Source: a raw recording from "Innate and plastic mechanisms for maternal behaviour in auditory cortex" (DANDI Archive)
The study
Isolated mouse pups emit ultrasonic distress calls, and virgin females can learn to retrieve pups while co-housed with a mother and litter. The authors imaged calcium in excitatory or inhibitory neurons of the auditory cortex of female mice during pure tones, recorded pup calls, and calls morphed in tempo, to ask how much cortical sensitivity to calls is innate and how experience and oxytocin shape it.

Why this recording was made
It is one of many in the collection. The mouse (C57BL/6) is a pup-naive virgin female never co-housed with pups, a control for hearing calls under the microscope on three consecutive days; this is day 2. Calls with altered inter-syllable intervals were played, but sound times are not stored, and the exact meaning of the session code (two call names with numbers) is not explained. Single grey panel: in vivo two-photon imaging of a calcium indicator (not named) in excitatory neurons; a cell brightens as calcium rises with firing. About 3.9 raw frames per second; the clip is 58.11 s (228 frames) from raw frames 63-296 of 1220. Running mean of 7 frames (1.8 s), which blurs fast onsets; 1.3 px smoothing; fixed contrast; no motion or bleaching correction. Fine flicker is photon noise. Scale not recorded; orientation may be rotated or mirrored.

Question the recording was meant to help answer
Do excitatory neurons in a naive female's auditory cortex change their calcium signal while tempo-morphed pup calls are played, and if so, which cells and when?

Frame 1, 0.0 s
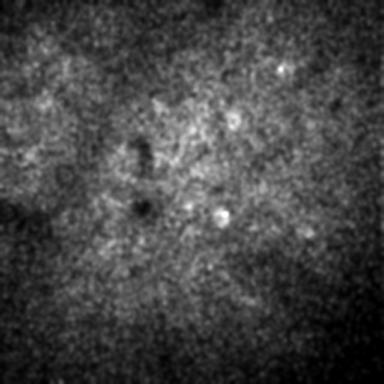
Excitatory neurons of the auditory cortex carry a calcium indicator here, so each spike burst, by opening voltage-gated calcium channels, should brighten the cell body. Sound reaches these cells through the thalamus and through neighbouring cortical neurons, while local inhibition, unlabelled here, usually keeps their firing sparse and brief. Pup calls are rhythmic trains of syllables, and the experiment asks whether neurons in a female without pup experience respond when that rhythm is altered.

At the start, the network looks mostly quiet: only a few somata stand out from a diffuse glow, which is probably neuropil, the mesh of dendrites and axons. One neuron above the centre shows a bright rim around a dimmer middle, as expected when the indicator stays in the cytoplasm and out of the nucleus. A second, below the centre, is brighter and more filled, which could mean raised calcium, high expression or an unhealthy, indicator-filled nucleus; one frame cannot separate these. Smaller bright spots may be out-of-focus somata or processes. The dark gaps left of centre are probably blood vessels, which exclude the indicator. Because sound times are missing, later brightening can show activity but cannot by itself be assigned to a call.

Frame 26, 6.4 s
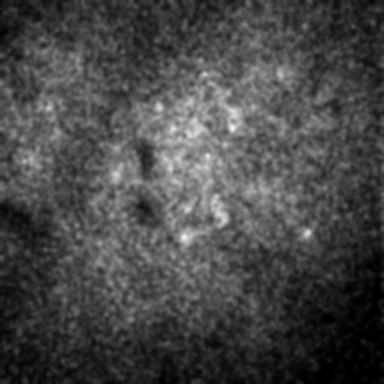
The excitatory neuron just to the lower left of the bright cell below the centre probably fired a brief burst. Its soma comes up from the neuropil at about 1 s and is lost again by 3 s, which, allowing for the running mean, means a real rise of about half a second. A rise confined to one soma, while neighbouring cells and vessels hold still, fits spike-driven calcium entry followed by clearance through pumps and buffers. Such sparse firing could be spontaneous or call-evoked. The cell left of the rimmed neuron also stands out at 2-3 s, but by no more than photon noise produces elsewhere in this bright neuropil, so it is only a weak candidate. The small source toward the upper right loses almost half its excess brightness after 3 s, perhaps calcium falling after earlier firing.

The change at 6.4 s is different. The lower-left neuron is bright again, but the bright cell beside it weakens and smears, the upper vessel gap changes outline and the fine pattern of the neuropil starts to lose its match with earlier frames. Calcium does not reshape vessels, so the brain is probably moving. I would not read that dimming as silencing, and this second brightening is less secure than the first.

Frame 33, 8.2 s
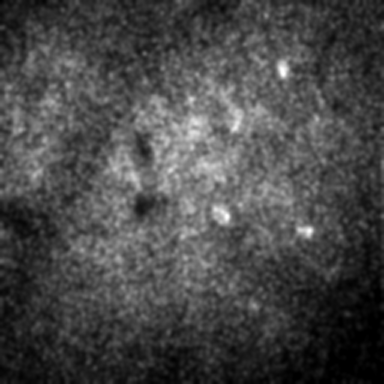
The brain probably makes one abrupt jump at about 7.2 s and then settles, rather than drifting back slowly. The fine pattern of the neuropil is disrupted for about as long as the running mean lasts, from 6.2 s to just after 8 s, so the movement itself took only a fraction of a second. A startle or other body movement could cause this, but nothing here records behaviour. Below the centre, the bright neuron regains a compact soma by 8.2 s as the tissue settles. Its lower-left neighbour fades over the same time, which either a brief burst or a few displaced frames would produce.

The two small sources at the upper right and lower right behave differently. The upper-right one dims during the jump and then climbs to about twice its earlier excess brightness by 8.2 s, while the lower-right one has been growing since about 7 s. Both now exceed their level before the jump although the tissue is nearly back in place, so rising calcium is a reasonable reading, alongside a small lasting shift in depth. No clear call response can be identified here.

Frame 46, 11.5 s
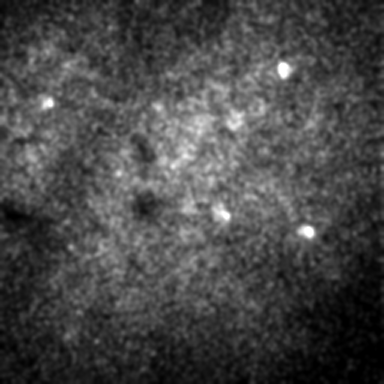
Three separated excitatory neurons are now probably raising their calcium together, in tissue that has stopped moving. The upper-right and lower-right sources keep brightening until about 11 s, and the upper-left one joins from about 10 s, gaining more than twofold in excess brightness by 11.5 s. Over these seconds the neuropil pattern is stable again, and the vessel gaps, the rimmed cell and the neuron below the centre keep their outlines within photon noise. A shift in depth large enough to bring three somata into view should have altered those structures as well.

The rises are slow, taking two to four seconds, which is longer than the running mean alone would produce. Repeated spiking that builds up calcium would do this, and a shared input, such as a common sound or a change in arousal, could recruit all three cells. Sounds are being played but their times are unknown, so I cannot choose between these. A small axial shift that affects a few bright cells most is not fully excluded.

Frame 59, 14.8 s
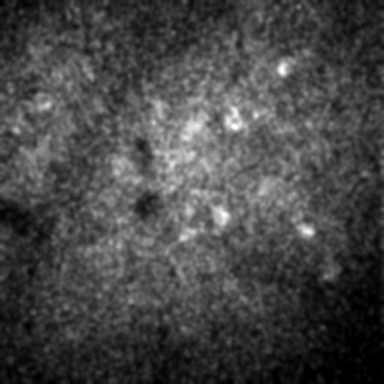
A neuron below the lower-right source probably fires one brief burst. Its soma-sized patch is at background at 12.8 s, stands at about twice the local background from 13.3 s to 14.6 s and is fading by 14.8 s. Allowing for the running mean, the underlying rise lasted about half a second around 13.8-14.3 s. Nothing else in the neighbourhood changes with it, and the neuropil pattern and vessel gaps hold still, so spike-driven calcium entry is likelier than refocusing.

Meanwhile the three neurons that had brightened together dim together. The upper-left source loses about half its excess brightness between 11.5 and 14.8 s, while the upper-right and lower-right sources lose about a third. They fade in place, as calcium would when it is cleared faster than new spikes admit it. A shared input that has ended, or a passing change in arousal, would explain why separated cells fall in the same seconds.

By 14.8 s the neuron to the lower left of the bright cell below the centre is coming up again. None of this can be tied to a call.

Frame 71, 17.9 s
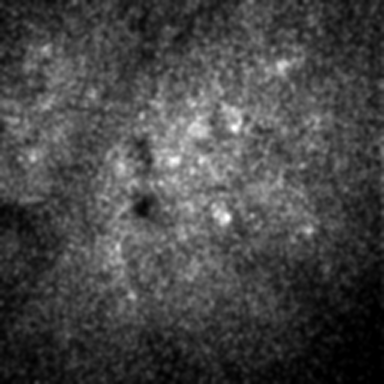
The neuron to the lower left of the bright cell below the centre probably fires another short burst. Its soma stands out from 14.8 s to 16.4 s, just about the length of the running mean, so the real calcium rise was brief, centred near 15.4 s. The bright cell beside it keeps the same brightness and outline within photon noise, and so do the vessel gaps and the neuropil. The signal therefore belongs to this one cell rather than to a change of depth. It reaches a similar level to its brightening near 6-7 s, which movement had made hard to read.

The upper-right and lower-right neurons go on dimming, each losing about half of its remaining excess brightness by 17.9 s. That continues the shared decline that began at about 12 s, and it fits calcium clearing as their firing slows.

The cell left of the rimmed neuron looks rounder at about 16-17.5 s, but only by as much as noise alone produces there. At 17.9 s a small spot low on the left starts to brighten. Which of these changes, if any, follows a call remains unknown.

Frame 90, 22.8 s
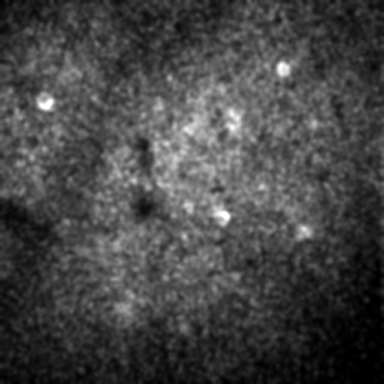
A neuron low on the left probably fires, and its dendrite lights up with it. At about 18.7-19.2 s a small bright spot, a thin process running up from it toward the lower vessel gap, and a broader soma-sized patch beneath all brighten. The spot and process fade by about 20-20.5 s while the patch lingers, as expected if calcium clears faster from a thin dendrite than from a soma. In visual cortex, calcium signals in the dendritic trunk and soma of layer 5 pyramidal neurons are tightly coupled (PMC6974354). The neuropil and vessels hold still, so a process merely crossing focus is less likely.

The upper-left neuron then begins a second, stronger rise. It is faint until about 21 s and roughly two and a half times brighter, in excess of its surroundings, by 22.8 s. A dimmer upper part and bright lower edge suggest a soma with its nucleus excluded. The upper-right and lower-right neurons rise in the same seconds, as they did at 8-11.5 s. Shared input recruiting the same three cells twice now looks plausible, although a small shift in depth cannot be ruled out completely.

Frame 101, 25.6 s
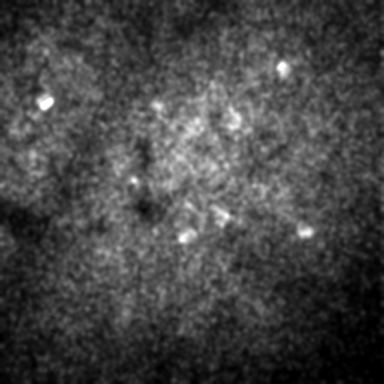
Two neurons are probably active at once, each with its own time course. The upper-left neuron keeps brightening until about 24.8 s, when it reaches its highest level so far, and its dimmer part fills in, as out-of-focus light from a strongly active cytoplasm could make it do. A rise of four seconds needs repeated spiking, or an indicator slow enough to add up successive bursts. A fainter cell near the lower edge of the tissue rises with it and peaks near 24 s. The upper-right neuron is bright from 23 s and the lower-right one stays raised, so several separated cells share this period.

The neuron to the lower left of the bright cell below the centre is nearly blank until 24.1 s, then climbs steadily through 25.6 s. Its brighter neighbour dims only slightly and keeps its overall outline within photon noise, and the vessel gaps do not change. The two cells are therefore not trading places through focus, and this cell is probably firing. Its rise starts as the upper-left neuron peaks, so the two need not share the same drive.

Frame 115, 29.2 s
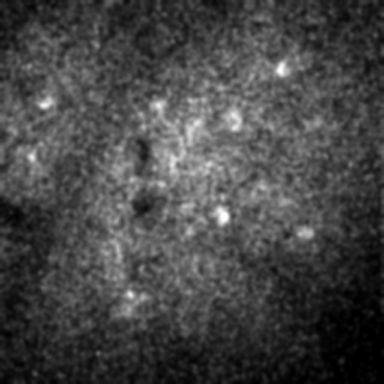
The neuron to the lower left of the bright cell below the centre reaches its strongest signal so far and then falls silent. It peaks at 26.1 s and is back to background by about 28.4 s. Allowing for the running mean, the rise lasted about two seconds, longer than its earlier brief bursts, as a run of spikes would produce. The bright cell beside it dips slightly and recovers, without a change of outline beyond photon noise, and the vessel gaps hold still, so I read this as calcium rather than movement.

The upper-left neuron loses about half its excess brightness between 25.6 and 28 s, in place and over steady tissue, as calcium would when firing slows. The lower-right neuron declines more gradually, while the upper-right source stays bright. The three cells that rose together therefore do not fall together, which suggests each has its own drive as well as any shared one.

At 29.2 s the spot and thin process low on the left brighten again, with the soma-sized patch below them. This is the same combination seen near 19 s, so the neuron and its dendrite are probably starting a second burst.

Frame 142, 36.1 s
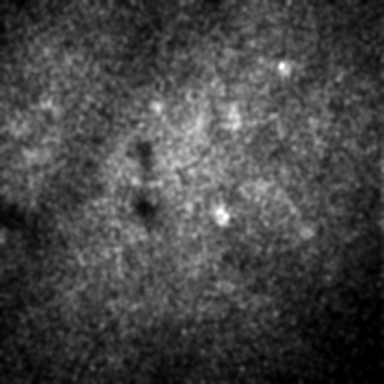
The neuron low on the left gives the clearest soma-and-dendrite calcium signal so far. At about 30 s its bright spot and the thin process running up from it brighten together, and the soma-sized patch below peaks slightly later, at about 31 s. The dendrite is back near its earlier level by 31.5 s, whereas the patch fades only by about 34 s. Calcium should clear faster from a thin process than from a soma, so this order fits spikes invading the dendrite better than a tilted process crossing focus. Nothing else in the tissue changes with it, apart from slow changes in other cells.

The upper-left neuron makes a third, smaller rise at 31.5-33 s and has faded by 34 s. The lower-right neuron brightens briefly at about 33 s and the upper-right one at about 34 s. These three again change in the same few seconds, though not in step, so a shared input with different strengths or delays is possible.

The neuron below the centre and its outline stay the same within photon noise, and its lower-left neighbour is silent throughout. There is neither a network-wide rise nor a network-wide silencing.

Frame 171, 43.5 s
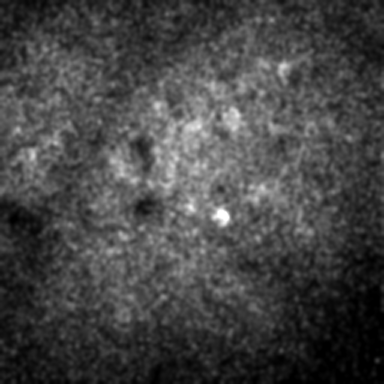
The neuron below the centre probably becomes active late in this interval. It stays near its usual level until about 41 s, then rises to about one and a half times its usual excess brightness at 43 s and is still raised at 43.5 s. It brightens in place, the neuropil pattern and vessels are steady, and the small dark gap above it, probably a capillary or unlabelled cell, has been there for most of the clip. Spike-driven calcium entry therefore fits better than refocusing.

Other cells are doing the opposite. The upper-right neuron stays bright to about 40 s and falls by nearly half by 42 s, while the lower-right and upper-left neurons sink to their lowest levels of the clip so far. The same three neurons that rose together earlier are now quiet together, as this separate cell rises. That could mean two groups with different inputs, although a single exchange may be chance.

The thin process and spot low on the left reappear weakly at about 38-40 s, probably a smaller burst in the same neuron and dendrite. The cell left of the rimmed neuron changes no more than noise does.

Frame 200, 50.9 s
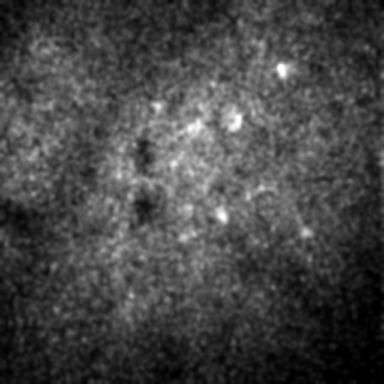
Two neighbouring neurons are probably active together. The bright cell below the centre stays above its usual level, with a second, smaller peak at about 46 s, and is back to normal by about 48 s. The neuron to its lower left is at background at 44.8 s, bright at 46-47 s and gone by 49 s, a rise lasting roughly one and a half seconds once the running mean is allowed for. They brighten at the same time here, whereas the bright cell dipped slightly when its neighbour fired at 26 s, so the two are not simply swapping in and out of focus. The lower-left cell then starts a weaker rise at about 50.2 s, still visible at 50.9 s.

The neuropil and vessel gaps hold still within photon noise, so these changes need no movement to explain them.

From about 46 s the upper-right neuron climbs again, nearly doubling its excess brightness by 50.9 s, while the upper-left one stays dim. A thin curved process appears right of centre at 50-51 s, perhaps a dendrite or axon carrying a brief calcium signal. None of these changes can be tied to a call.

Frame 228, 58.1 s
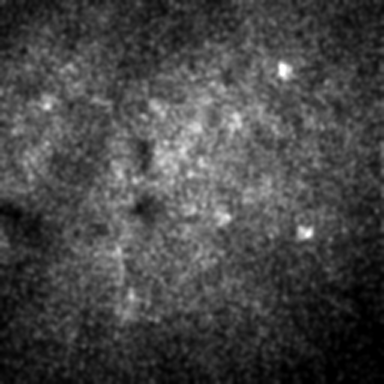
Several neurons are active as the clip ends, each on its own schedule. The lower-right neuron is modest until about 55 s, rises by more than half to 56-57 s and is still bright at 58.1 s. The upper-left neuron runs earlier, emerging at about 52 s, peaking at 54-54.5 s and partly fading by 56 s. The upper-right one is bright throughout, with peaks at about 52-53 s and 57 s. Overlapping but unequal rises suggest a shared drive plus separate firing; a small tilt or depth shift is less likely, because the vessels and neuropil hold still.

The neuron low on the left and its dendrite brighten together twice more, at about 52 s and again from 57.5 s. They also did so near 19 and 30 s. This repeated pairing of one soma with one process, while nothing around them moves, makes firing the better explanation.

The neuron to the lower left of the bright cell below the centre ends its weak burst by 52 s and then stays near background. The bright cell itself is slightly dimmer at the end. There is no network-wide rise, and without sound times neither a call response nor its absence can be concluded.

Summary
Excitatory neurons of the auditory cortex receive sound through the thalamus and neighbouring cortical cells, and in awake rats a sound strongly drives fewer than 5% of neurons at any instant (PMC2214813). Spikes admit calcium and brighten the soma; pumps and buffers then clear it. Here fewer than ten cells clearly changed against a steady neuropil. The neuron to the lower left of the bright cell below the centre brightened briefly near 2, 7, 15, 26, 47 and 51 s. A neuron low on the left and its dendrite brightened together near 19, 30, 52 and 58 s. The upper-left, upper-right and lower-right neurons rose and fell over several seconds, and often together. The bright cell below the centre was raised from about 42 to 47 s, and a cell below the lower-right one flashed once near 14 s.

Movement explains little of this. The brain made one abrupt jump at about 7.2 s and was back within about a second. Otherwise vessel gaps, neuropil and the rimmed cell kept their outlines within photon noise.

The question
The movie answers the first part: yes, individual excitatory neurons in this naive female change their calcium signal in a session in which morphed calls were played. The best cases are the lower-left neighbour (apart from its event at 7 s, which overlaps the jump), the soma and dendrite low on the left, the upper-left neuron (10-13, 21-28 and 52-55 s) and the lower-right neuron (7-13 and from 55 s). Most changed while surrounding structure held still, which makes firing the likeliest cause, although a small shift in depth is not fully excluded for the slow signals. Whether any change follows a call is not answered: sound times are missing and no repeats can be aligned. Cells that look silent may still have fired, because under population imaging conditions often fewer than 10% of isolated single spikes are detected (PMC8060029). One naive female also cannot separate innate tuning from experience.

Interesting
1. The upper-left, upper-right and lower-right neurons share slow rises (pairwise correlations 0.5-0.7), while the neuron below the centre was raised when all three were low. Shared input or arousal could bind the three; a subtle axial shift is the alternative. Confidence is moderate for the co-variation and low for its cause. Sound times, face and running video, and a calcium-independent structural marker would separate these.

2. In the neuron low on the left, the dendrite dims within about a second while the soma takes about three, after the burst at 30 s. Faster clearance from a thin process would explain this, as would unequal out-of-focus light. Confidence is moderate; faster imaging of this cell without averaging would test it.

3. The neuron below the centre looks filled, which could suggest indicator in its nucleus and an unhealthy cell. Yet in another recording of what appears to be the same field that day, it brightened to about 2.6 times its usual level, and the cell left of the rimmed neuron, hardly active here, brightened more than twofold. Both can therefore respond strongly, and their quiet here probably reflects their input or state. Confidence is moderate; repeated, timed calls across recordings would show whether sound decides which cells are active.

